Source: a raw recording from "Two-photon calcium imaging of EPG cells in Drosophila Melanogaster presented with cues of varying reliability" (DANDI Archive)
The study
EPG neurons are head-direction (compass) cells; their axons tile the protocerebral bridge, a row of glomeruli in which each half maps the full circle of directions. The authors ask how cue reliability shapes the head-direction signal and how cues are combined and learned.

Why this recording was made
It is one of many, from different flies, not chosen for what it shows. A head-fixed adult female Drosophila (fly 27, 60D05/GCaMP7f) walks on a ball with a bright stripe in closed loop. Gain is inverted (stripe moves the wrong way when the fly turns) until 19.8 s, ending an 800 s block, then normal. Recorded cumulative heading goes from 0 to about -400 degrees by 19.5 s, mostly after 6 s, barely changes from 21 to 28.5 s, then varies between about -350 and -480. Stripe position is not given. Two-photon imaging; GCaMP7f brightens with calcium. Top: fluorescence, mean of 12 planes, so depth is lost. Bottom: rise above each pixel's 20th percentile in the clip; leftover movement also shows. Three volumes are averaged per frame (about 0.33 s); 183 frames, 0 to 59.46 s. Motion-corrected and smoothed; the view is rotated 90 degrees and may be mirrored. Scale not recorded.

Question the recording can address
How is EPG activity distributed along the bridge over time, and how does it relate to the fly's turning and the gain switch?

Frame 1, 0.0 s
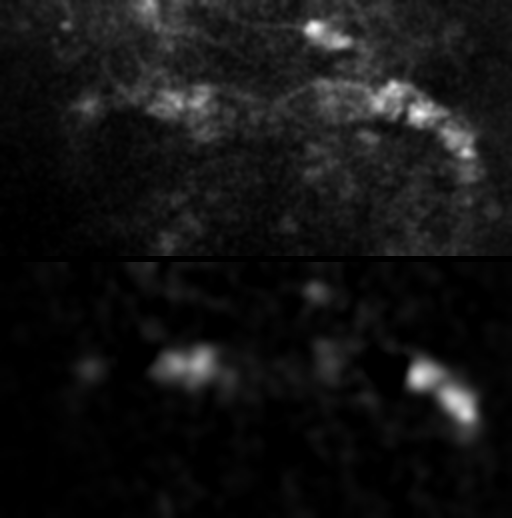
EPG neurons form the fly's compass. In other work, each has dendrites in one wedge of the ellipsoid body ring and an axon in one bridge glomerulus. Local excitation and broad inhibition, notably through Delta7 cells in the bridge, sustain a single activity bump on the ring, which appears as one copy in each half of the bridge (PMC9477501). PEN neurons shift it when the fly turns, and ring neurons anchor it to visual cues through plastic inhibitory synapses. Here inverted gain sets self-motion against the stripe, and the switch to normal gain at 19.8 s tests which input steers the bump and whether the mapping was relearned.

At this moment the network holds a localized heading estimate. GCaMP7f reports raised calcium in about two neighbouring glomeruli toward the outer end of the brighter half, and in a weaker pair partway toward the midline in the other half. These unmirrored positions fit two shifted copies of one bump. The glomerulus just medial to the stronger bump is bright in raw fluorescence yet shows no rise. The rise is measured against a baseline taken within this clip, so this glomerulus may be partly active too. The bright body off the bridge is probably an EPG soma or neurite. One frame cannot show which input sets this heading.

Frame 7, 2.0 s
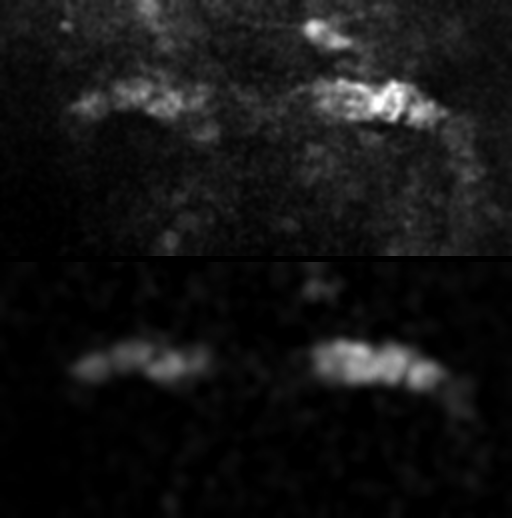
The compass bump is moving along the bridge, and its two copies travel the same way: medially in the brighter half, laterally in the other. This supports the earlier reading of one ring bump projected twice. For about a second the active glomeruli hold their place while the outermost one starts to fade. From 1.3 s calcium rises in the more medial glomeruli, including the one that sat at baseline, and by 2.0 s the outer end is nearly silent. The other half follows at 1.6 to 2.0 s, recruiting its outer glomeruli.

Each copy is now broader and dimmer per glomerulus, probably because GCaMP7f decays slowly and volumes are averaged while the bump moves, although weaker inhibition could also widen it. The shift is about two glomeruli, nominally 90 degrees of heading. Most recorded turning comes after 6 s, so drift or conflicting stripe input may contribute to PEN-driven rotation, but this interval cannot separate them.

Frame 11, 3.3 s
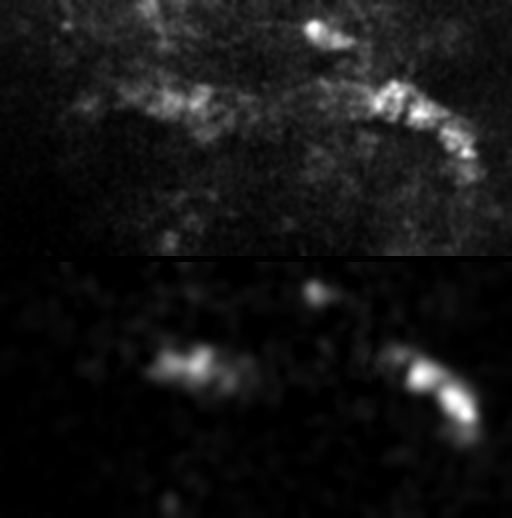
The compass bump reverses and swings back to about where it began, so the earlier shift was an excursion rather than the start of a steady rotation. It first pauses at 2.3 to 2.6 s in the medial glomeruli of the brighter half and the outer ones of the other. By 2.9 s calcium spans old and new positions in both halves, and by 3.3 s only the original regions stay strongly active. The bump narrows when it holds still and widens when it moves, which favours averaging and GCaMP7f decay over weakened inhibition. A sweep and a jump look alike at this rate.

A brief turn back could drive the return through PEN neurons, or stripe-driven ring neurons could pull the bump to a favoured heading; these frames do not decide.

The off-bridge body brightens to a peak at 2.9 s, then dims, trailing the medial glomeruli. This supports an EPG soma whose axon probably ends there, with calcium changing more slowly than in its terminals.

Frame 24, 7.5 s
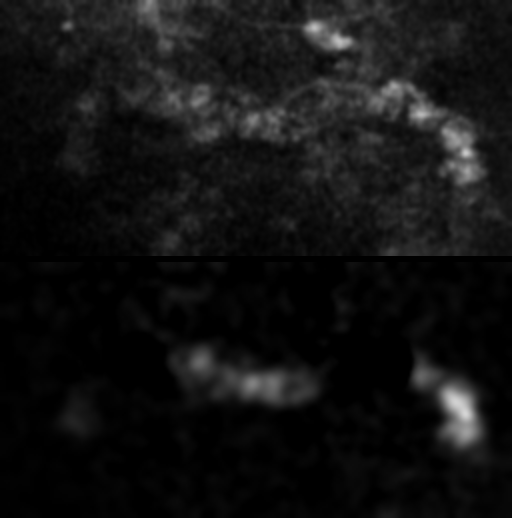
The fly's compass holds its heading, wavers, then starts to rotate. Until 6.2 s both copies of the bump stay over the same glomeruli with only small changes in balance between neighbours, which shows that the network can sustain an estimate while heading changes little. The off-bridge body fades by about 5 s, as expected of a soma clearing calcium slowly.

At 6.5 s calcium rises in the medial glomeruli of the brighter half, a brief step toward the 2.0 s position, and at 6.9 s activity is weak and spread over most of the bridge. By 7.5 s the bump has re-formed on the opposite side of its old place: it lies laterally in the brighter half, where the outermost glomerulus joins, and toward the midline in the other half, with old and new glomeruli active together there. Activity also reaches across the midline, and the far outer end of the weaker half brightens. These are adjacent headings at the ends of the two maps, so the bump is beginning to straddle the seam of the circular map.

The onset accompanies recorded turning of about 16 degrees per second from 6 to 7.5 s, so PEN drive is plausible. The stripe moves too, however, and without its position or the view's handedness, direction alone cannot separate them.

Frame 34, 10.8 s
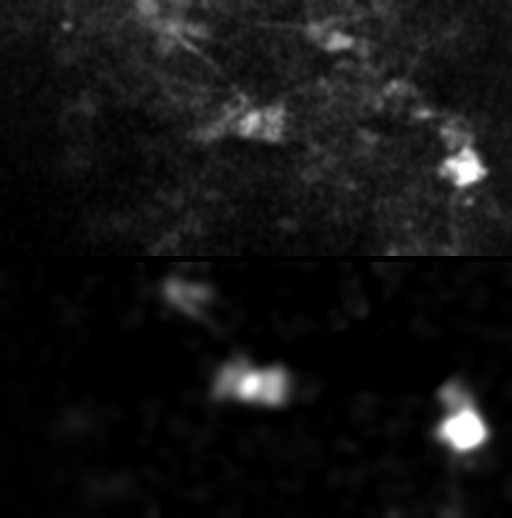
The compass finishes its rotation straddling the seam of the circular map, steps back slightly and then settles into a stronger, more compact bump. By 8.2 s the bump has turned roughly 100 degrees since 6.2 s. EPG calcium fills glomeruli on both sides of the midline while the outer ends of both halves are also active. The two ends of a half represent adjacent headings, so this is one bump lying across the seam. By 9.1 s the outermost glomerulus dominates the brighter half as its neighbour dims. That neighbour partly recovers by 9.8 s while the brighter half's most medial glomeruli and the weaker half's outer end fade together, a small matched step back.

From 9.8 s the outermost glomerulus is much brighter. Sustained firing at one heading probably lets GCaMP7f accumulate there while Delta7 inhibition sharpens the edges; greater overall drive is also possible. The recorded heading keeps changing in one direction, by 28 degrees from 9 to 10.5 s, while the bump steps back and then holds. The bump is therefore not simply following self-motion here, and the inverted stripe is a likely competing input.

A different off-bridge fibre brightens gradually and leads toward the active glomeruli of the weaker half, probably the neurites of EPG neurons now firing.

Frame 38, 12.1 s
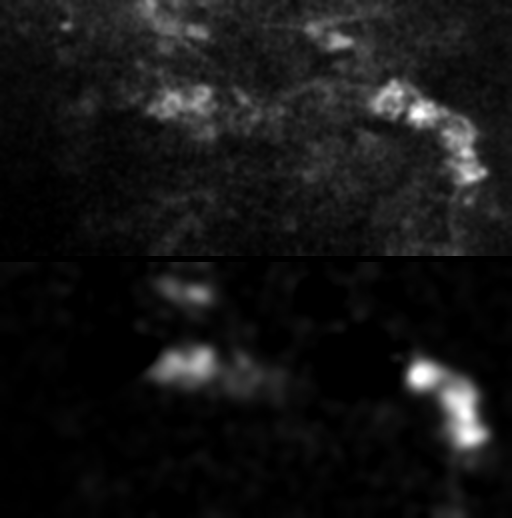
The compass bump swings back in the direction of the first excursion, opposite to the rotation that began near 7.5 s. It starts slowly: from 11.1 to 11.8 s the second glomerulus of the brighter half gains calcium while activity at the midline fades. By 12.1 s activity reaches further medially in the brighter half as the outermost glomerulus dims, and the other half is active mainly in more lateral glomeruli. The old glomeruli still glow, as slow GCaMP7f decay predicts.

The fly turns quickly here, about 107 degrees from 10.5 to 12.0 s, in the same direction as at 6 to 9 s, yet the bump now moves the opposite way. Simple one-way self-motion integration cannot explain both movements. A pull from the inverted stripe, which moves opposite to its natural direction, would fit; the 1.5 s heading samples show no counter-turn.

One still more medial glomerulus brightens in raw fluorescence without registering a rise, probably because its clip baseline includes activity.

The off-bridge fibre dims as the medial glomeruli fade, supporting an EPG neurite.

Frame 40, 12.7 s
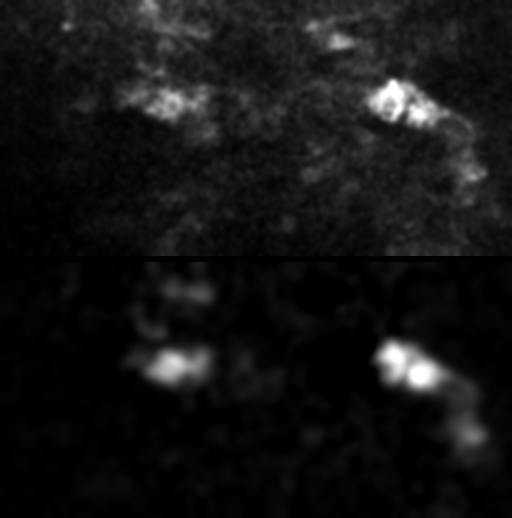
The compass bump completes most of its swing and slows: the glomeruli it left lose most of their calcium while those it entered strengthen. In the brighter half, the medial glomerulus that was bright without a measured rise climbs above baseline at 12.4 s and matches its neighbour by 12.7 s, as the lateral glomeruli fade. In the other half, activity tightens over more lateral glomeruli, with a faint signal just beyond them, while the medial trail almost disappears. This matched shift suggests a displaced heading estimate rather than a local change in excitability.

Moving inhibition, probably including Delta7 input, could silence the old EPGs while GCaMP7f decay leaves a trace. The outermost glomerulus keeps more signal than its inner neighbour, perhaps because it held the most calcium earlier.

The fading off-bridge fibre still follows the abandoned glomeruli, and a faint curved process appears beside the other half, possibly a neurite of newly active EPGs. What drives the swing remains unresolved.

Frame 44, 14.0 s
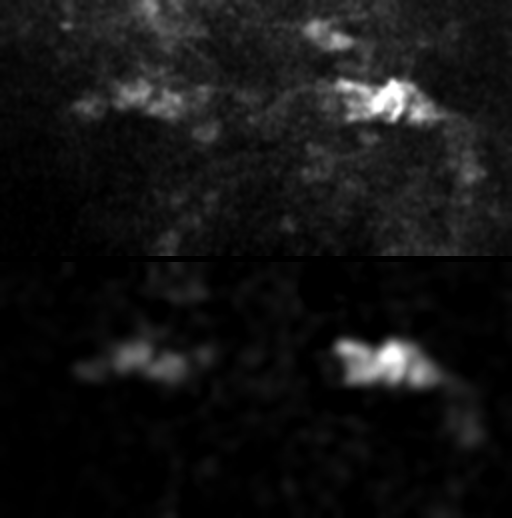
The compass pauses and then rotates further the same way. Until 13.4 s the same EPG glomeruli stay active. A slight matched rebound then appears: calcium rises again just inside the outermost glomerulus of the brighter half and at the medial edge of activity in the other.

From 13.7 s a more medial glomerulus of the brighter half switches on, and by 14.0 s it is strongly active while the more lateral ones dim. The other half recruits progressively more lateral glomeruli and loses its medial signal. This matched step, roughly one glomerulus (nominally 45 degrees), in under a second suggests renewed PEN or visual drive, not a slow fade. Each copy widens as it moves, again fitting GCaMP7f lag.

The curved process fades although the glomerulus beside it gains calcium, which weakens my suggestion that it belongs to newly active EPGs. The source of the drive remains unresolved.

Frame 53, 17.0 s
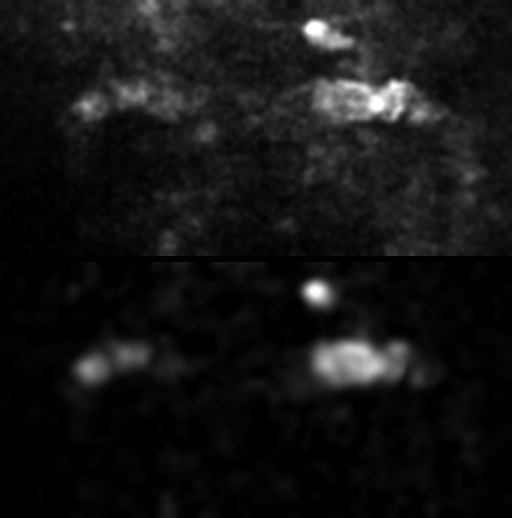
The compass bump rotates further in the same direction, with one brief reversal. By 15.0 s EPG calcium spreads into a still more medial glomerulus of the brighter half, while a lateral glomerulus of the other half strengthens. By 16.3 s both copies step back by about 30 degrees: a lateral glomerulus regains calcium in the brighter half as its medial edge dims, and the medial glomeruli of the other half recover. By 17.0 s these rebounds have largely gone and the more medial and more lateral positions dominate again. The recorded heading also reverses slightly, by 8 degrees from 15.0 to 16.5 s, so a small counter-turn probably contributed. From 10.5 to 16.5 s the bump has moved about one degree per degree of turning, but opposite in sign to 6 to 9 s. This fits control by the inverted stripe rather than by self-motion, although stripe position is not given. The outer arm of the brighter half fades, probably inhibited as the bump leaves.

The off-bridge body brightens from 15.0 s to a strong peak at 17.0 s, after the medial glomerulus filled, and a faint process appears between it and the bridge. This strengthens the reading of an EPG soma with its neurite. The gain is still inverted.

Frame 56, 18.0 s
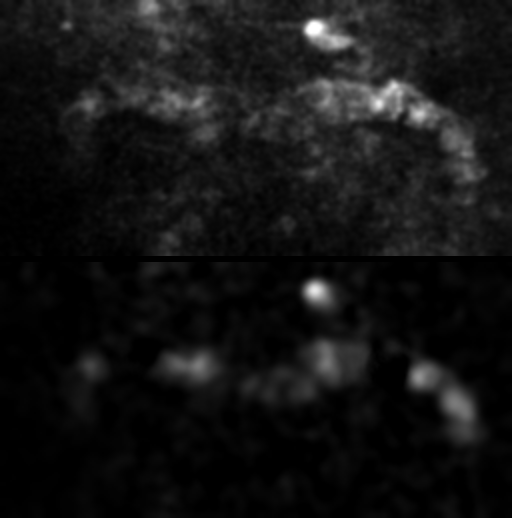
The compass bump rotates a little further and then loses its shape. At 17.3 s EPG calcium concentrates toward the medial side of the active region in the brighter half, and by 17.6 s it spreads faintly toward the midline while the other half extends to its outer end. By 18.0 s both halves are weakly active almost everywhere. The outer arm of the brighter half has brightened as its medial glomeruli dimmed, and in the other half glomeruli partway to the midline rekindle as the lateral ones fade. The rise splits into two sites at roughly opposite headings, matched in both halves. The lateral glomerulus between them shows no rise, but its raw fluorescence stays well above its level at 10 s, so it is not silent. A flattened or divided estimate is therefore likelier than a clean wrap round the map.

The recorded turning is modest, about 28 degrees per second from 16.5 to 18 s and slower than at 11 to 13 s, so fast PEN-driven rotation is unlikely to be the cause. Conflict between self-motion and the inverted stripe could weaken one heading and admit another; a jump with GCaMP7f lag could also contribute.

The presumed EPG soma dims only slightly, lagging its terminals as before.

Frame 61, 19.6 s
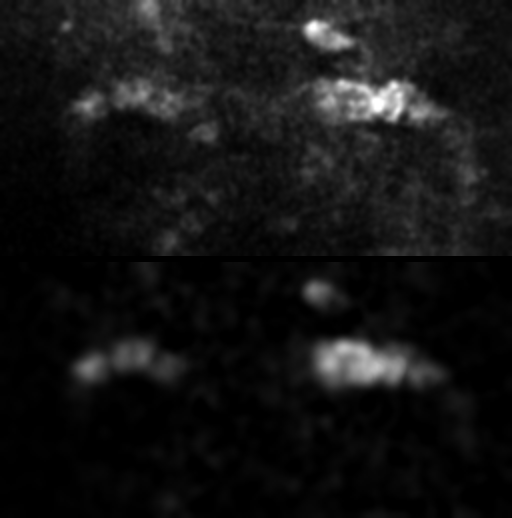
The heading estimate re-forms as one contiguous bump just before the gain switch. Until 18.9 s EPG activity stays weak and spread over most of both halves, about a second in all, with small maxima in the outer arm and the medial glomeruli of the brighter half. From 18.9 s the medial glomeruli strengthen, by 19.3 s the arm dims, and by 19.6 s about three neighbours dominate and the arm is nearly silent. The other half matches: its lateral glomeruli strengthen and the midline end clears.

The new bump lies within about one glomerulus of its 17.3 s position. Recorded heading changes by only 44 degrees from 18.0 to 19.5 s, so turning did not carry the bump round the whole circle. Local excitation and mutual inhibition probably restored a single bump near the old site, suppressing the rival activity; a brief jump away and back is also possible.

The presumed soma dims until 18.9 s, then recovers slightly as the medial glomeruli refill. This re-formation precedes 19.8 s, so the gain switch did not cause it.

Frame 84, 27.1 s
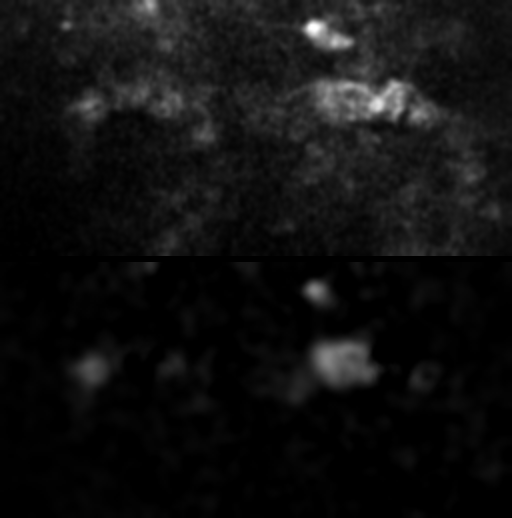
The compass passes the gain switch without an abrupt remapping, shifts briefly, then weakens while heading barely changes. From 20.6 to 21.6 s calcium rises in the lateral glomeruli of the brighter half and in the more medial ones of the other, a matched shift of roughly 50 degrees that has receded by 22.9 s. Recorded heading changes by less than 5 degrees, so turning cannot explain it; drift or stripe input could. From 23.5 s activity declines overall, and by 27.1 s the bump's peak has fallen by about a third. The measured rise survives mainly in two neighbouring medial glomeruli of the brighter half and one lateral glomerulus of the other. Their lateral neighbours still glow well above their silent levels, so the bump has dimmed without contracting much. It has also drifted medially in the brighter half, by roughly 75 degrees since 21.9 s.

With little turning, PEN drive should be weak; in other work EPG bump amplitude grows with turning speed and was higher when flies walked faster (PMC5440168), though walking speed is not given here. A steady heading alone is not enough, since activity stayed strong from 3 to 5 s. Gain has little influence without turning, so this says little about relearning.

The presumed soma brightens by 20.9 s and dims slowly, again lagging its terminals.

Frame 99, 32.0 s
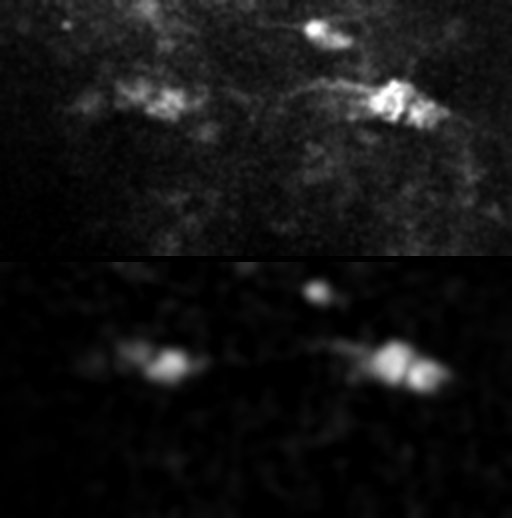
The compass regains strength as the fly starts turning again, then its bump shifts rapidly and sharpens. EPG calcium stays low through 29.4 s, with weak lateral activity from 28.7 s. By 30.4 s it has risen across most of the active part of the brighter half and in the medial glomeruli of the other. The rise follows the end of the steady heading at 28.5 s, so locomotor drive probably contributes.

The estimate first wavers: at 31.4 s the medial site in the brighter half and a lateral glomerulus of the other gain, while their rivals dim. By 32.0 s this has reversed, leaving two lateral glomeruli dominant in one half and a more medial one in the other. The old medial edge empties within about 0.6 s, so GCaMP7f lag alone cannot explain the broad activity at 30.4 s, and I relied on it too heavily earlier. Competition between headings under renewed excitation is plausible.

The presumed soma peaks at 31.4 to 31.7 s, following its medial glomerulus. A thin process, probably an EPG neurite, leads to the active lateral site. With normal gain, PEN and stripe inputs should agree, but the frames cannot test this.

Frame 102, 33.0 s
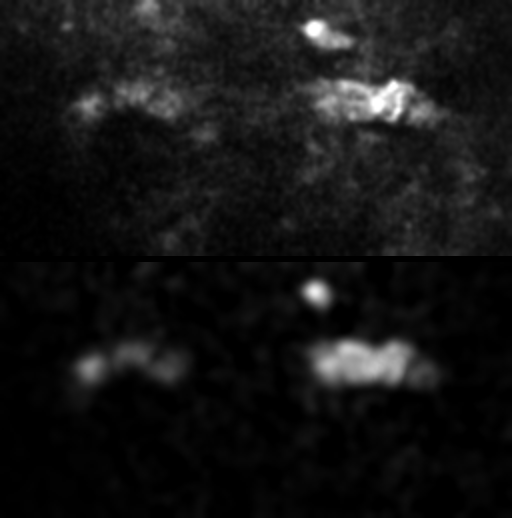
The compass bump holds for about a third of a second, then swings back toward the heading it had just abandoned, so the sharpening at 32.0 s was only a brief stop. By 32.7 s EPG calcium rises in the medial glomeruli of the brighter half, and by 33.0 s it reaches their medial edge while the most lateral active glomerulus loses most of its signal. The other half matches: its lateral glomerulus switches on and becomes strongest as its medial one dims.

The glomerulus between old and new sites stays active throughout, and the medial edge fills last, which favours a continuous rotation over a jump between competing headings. The most lateral site fades within about 0.7 s, so the broad bump at 33.0 s probably reflects real activity during movement plus some GCaMP7f lag. A counter-turn through PEN neurons, the stripe, or both could drive this.

The presumed soma brightens at 33.0 s with the medial glomeruli, supporting their link. The thin process fades by 32.3 s, before the lateral terminals do, so its assignment to them is less certain.

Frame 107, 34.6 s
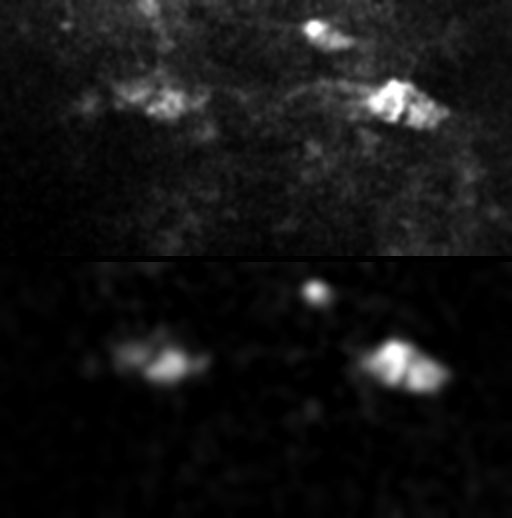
The compass bump completes its medial swing and then reverses, returning to the lateral heading it held at 32.0 s. Through 33.7 s the lateral glomeruli of the brighter half empty from the outer side inward, while a lateral glomerulus of the other half dominates. At 34.0 s both halves span old and new positions. By 34.3 s two lateral glomeruli lead in the brighter half and more medial ones in the other, and by 34.6 s the bump is compact and bright.

On the way back the medial edge clears before its lateral neighbour while the lateral glomeruli fill. This order favours a sweep across neighbouring EPGs and weakens my earlier idea of competing headings. The alternation covers roughly 65 degrees, about one and a half glomeruli. The recorded heading turns by about 29 degrees from 33.0 to 34.5 s as the bump returns, so left-right turning with PEN and stripe inputs agreeing is a plausible drive, though the bump moves further than these sparse samples.

The presumed soma peaks near 33.7 s, then dims after its medial glomeruli begin to empty.

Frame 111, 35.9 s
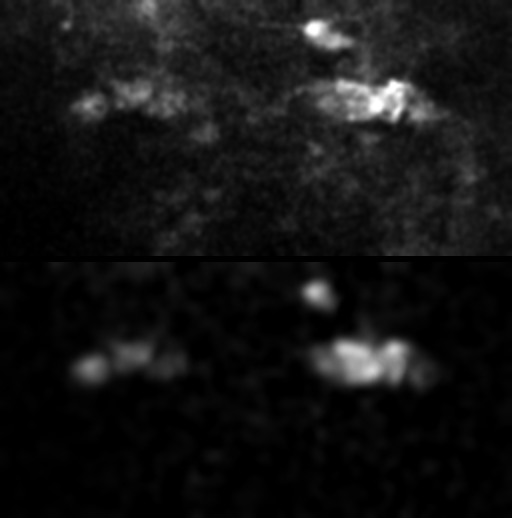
The compass bump holds its lateral heading until 35.0 s, then swings medially in the brighter half for the second time since 32 s. EPG calcium enters the next medial glomerulus at 35.3 s and reaches the medial edge by 35.6 s, while the most lateral active glomerulus fades steadily. By 35.9 s the peak has moved about one glomerulus, nominally 45 degrees. The other half matches: its lateral glomerulus switches on by 35.6 s and its more medial one fades.

Neighbours are recruited in order and the middle glomerulus stays active throughout, so a sweep across adjacent EPGs again fits better than competing headings. The peak drops as the bump widens, as expected if broad inhibition spreads a limited total activity over more cells, though GCaMP7f lag adds to the width. The recorded heading turns back by about 22 degrees from 34.5 to 36.0 s, so repeated left-right turning remains the simplest drive, through PEN neurons, the stripe or both.

The presumed soma dims until 35.3 s, then brightens slightly after its medial glomeruli begin to fill, keeping its usual lag.

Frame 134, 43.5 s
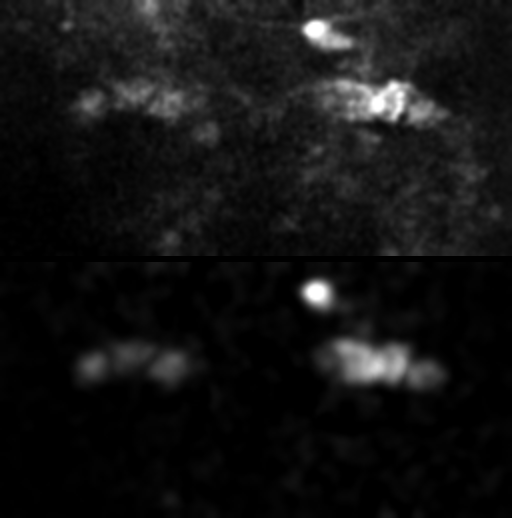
The compass finishes its medial swing, partly returns, and then holds an intermediate heading for several seconds before widening and drifting laterally in the brighter half. At 37.2 s EPG calcium is centred on the medial glomeruli there and a lateral glomerulus dominates the other half. By 38.6 s the lateral neighbour is active again while the medial edge dims, and the other half matches.

From 38.6 to 42.1 s the same large central glomerulus stays strongest, with only the flanks fluctuating, and the bump spans two to three glomeruli. Recorded heading stays within about 15 degrees over these seconds, so a steady estimate is expected. From 42.5 s the peak falls, a more lateral glomerulus joins, the bump widens to about three glomeruli, and the other half shifts weight toward the midline. This widening accompanies a slow drift, so averaging during movement could contribute, as could a weaker cue or recurrent drive.

The presumed soma stays bright throughout the plateau and begins to dim at 42.8 to 43.5 s, consistent with sustained firing of an EPG feeding the central or medial glomeruli.

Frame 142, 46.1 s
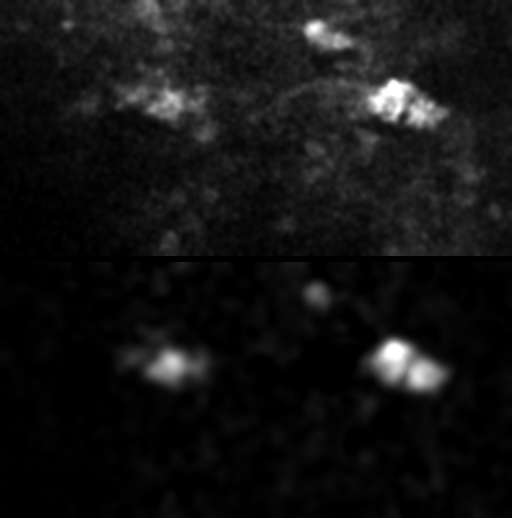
The compass bump stays broad for about another second, then moves to the lateral heading and becomes compact and stronger. Through 44.4 s, EPG calcium spans medial and lateral glomeruli of the brighter half at modest levels. By 44.8 s the medial edge has emptied and the large central glomerulus has dimmed while the two lateral glomeruli brighten. The other half matches: its lateral glomerulus fades and a more medial one takes over, with its midline-side neighbour joining weakly by 46.1 s.

The largest step takes roughly a third of a second, so the preceding width was probably not GCaMP7f lag alone. Recorded heading turns by about 29 degrees from 43.5 to 45.0 s, in the direction that went with lateral shifts at 34 s, so a turn acting through PEN and stripe inputs is the simplest cause. Broad inhibition, perhaps through Delta7 cells, could then concentrate activity at the new heading.

The presumed soma fades gradually to 46.1 s although the lateral pair stays bright. This separates it from the lateral glomeruli and fits the large central glomerulus or its medial neighbour.

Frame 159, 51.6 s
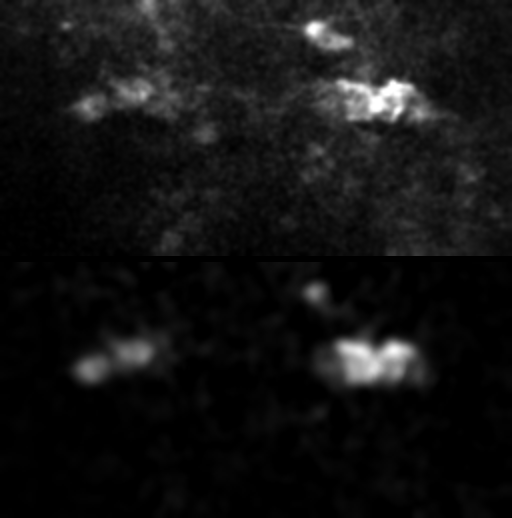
The compass keeps a lateral heading for about five seconds, with two small wobbles, then swings medially in the brighter half. At 46.4 to 47.0 s the bump edges further laterally and the next outer glomerulus lights faintly, matched toward the midline in the other half, as recorded heading reaches its extreme near 46.5 s. It then returns. Through 49.0 s the same two lateral glomeruli stay strongly active and their medial neighbour stays nearly silent, so the ring network sustains a compact estimate, probably through local excitation bounded by broad inhibition. At 50.0 s that medial neighbour rises to well over half of its range while the other half shifts weight laterally, a matched wobble that largely recedes by 50.6 s.

From 51.0 to 51.9 s the bump moves medially by about 80 degrees, nearly two glomeruli, with an intermediate, three-glomerulus stage at 51.3 s. This favours a sweep across adjacent EPGs, and recorded heading turns by 37 degrees in the matching direction from 51.0 to 52.5 s.

The presumed soma reaches baseline by 48.0 s despite strong lateral activity, hardly responds to the brief rise at 50.0 s, and brightens again only once the medial glomerulus refills for longer, which further supports a slow soma linked to it.

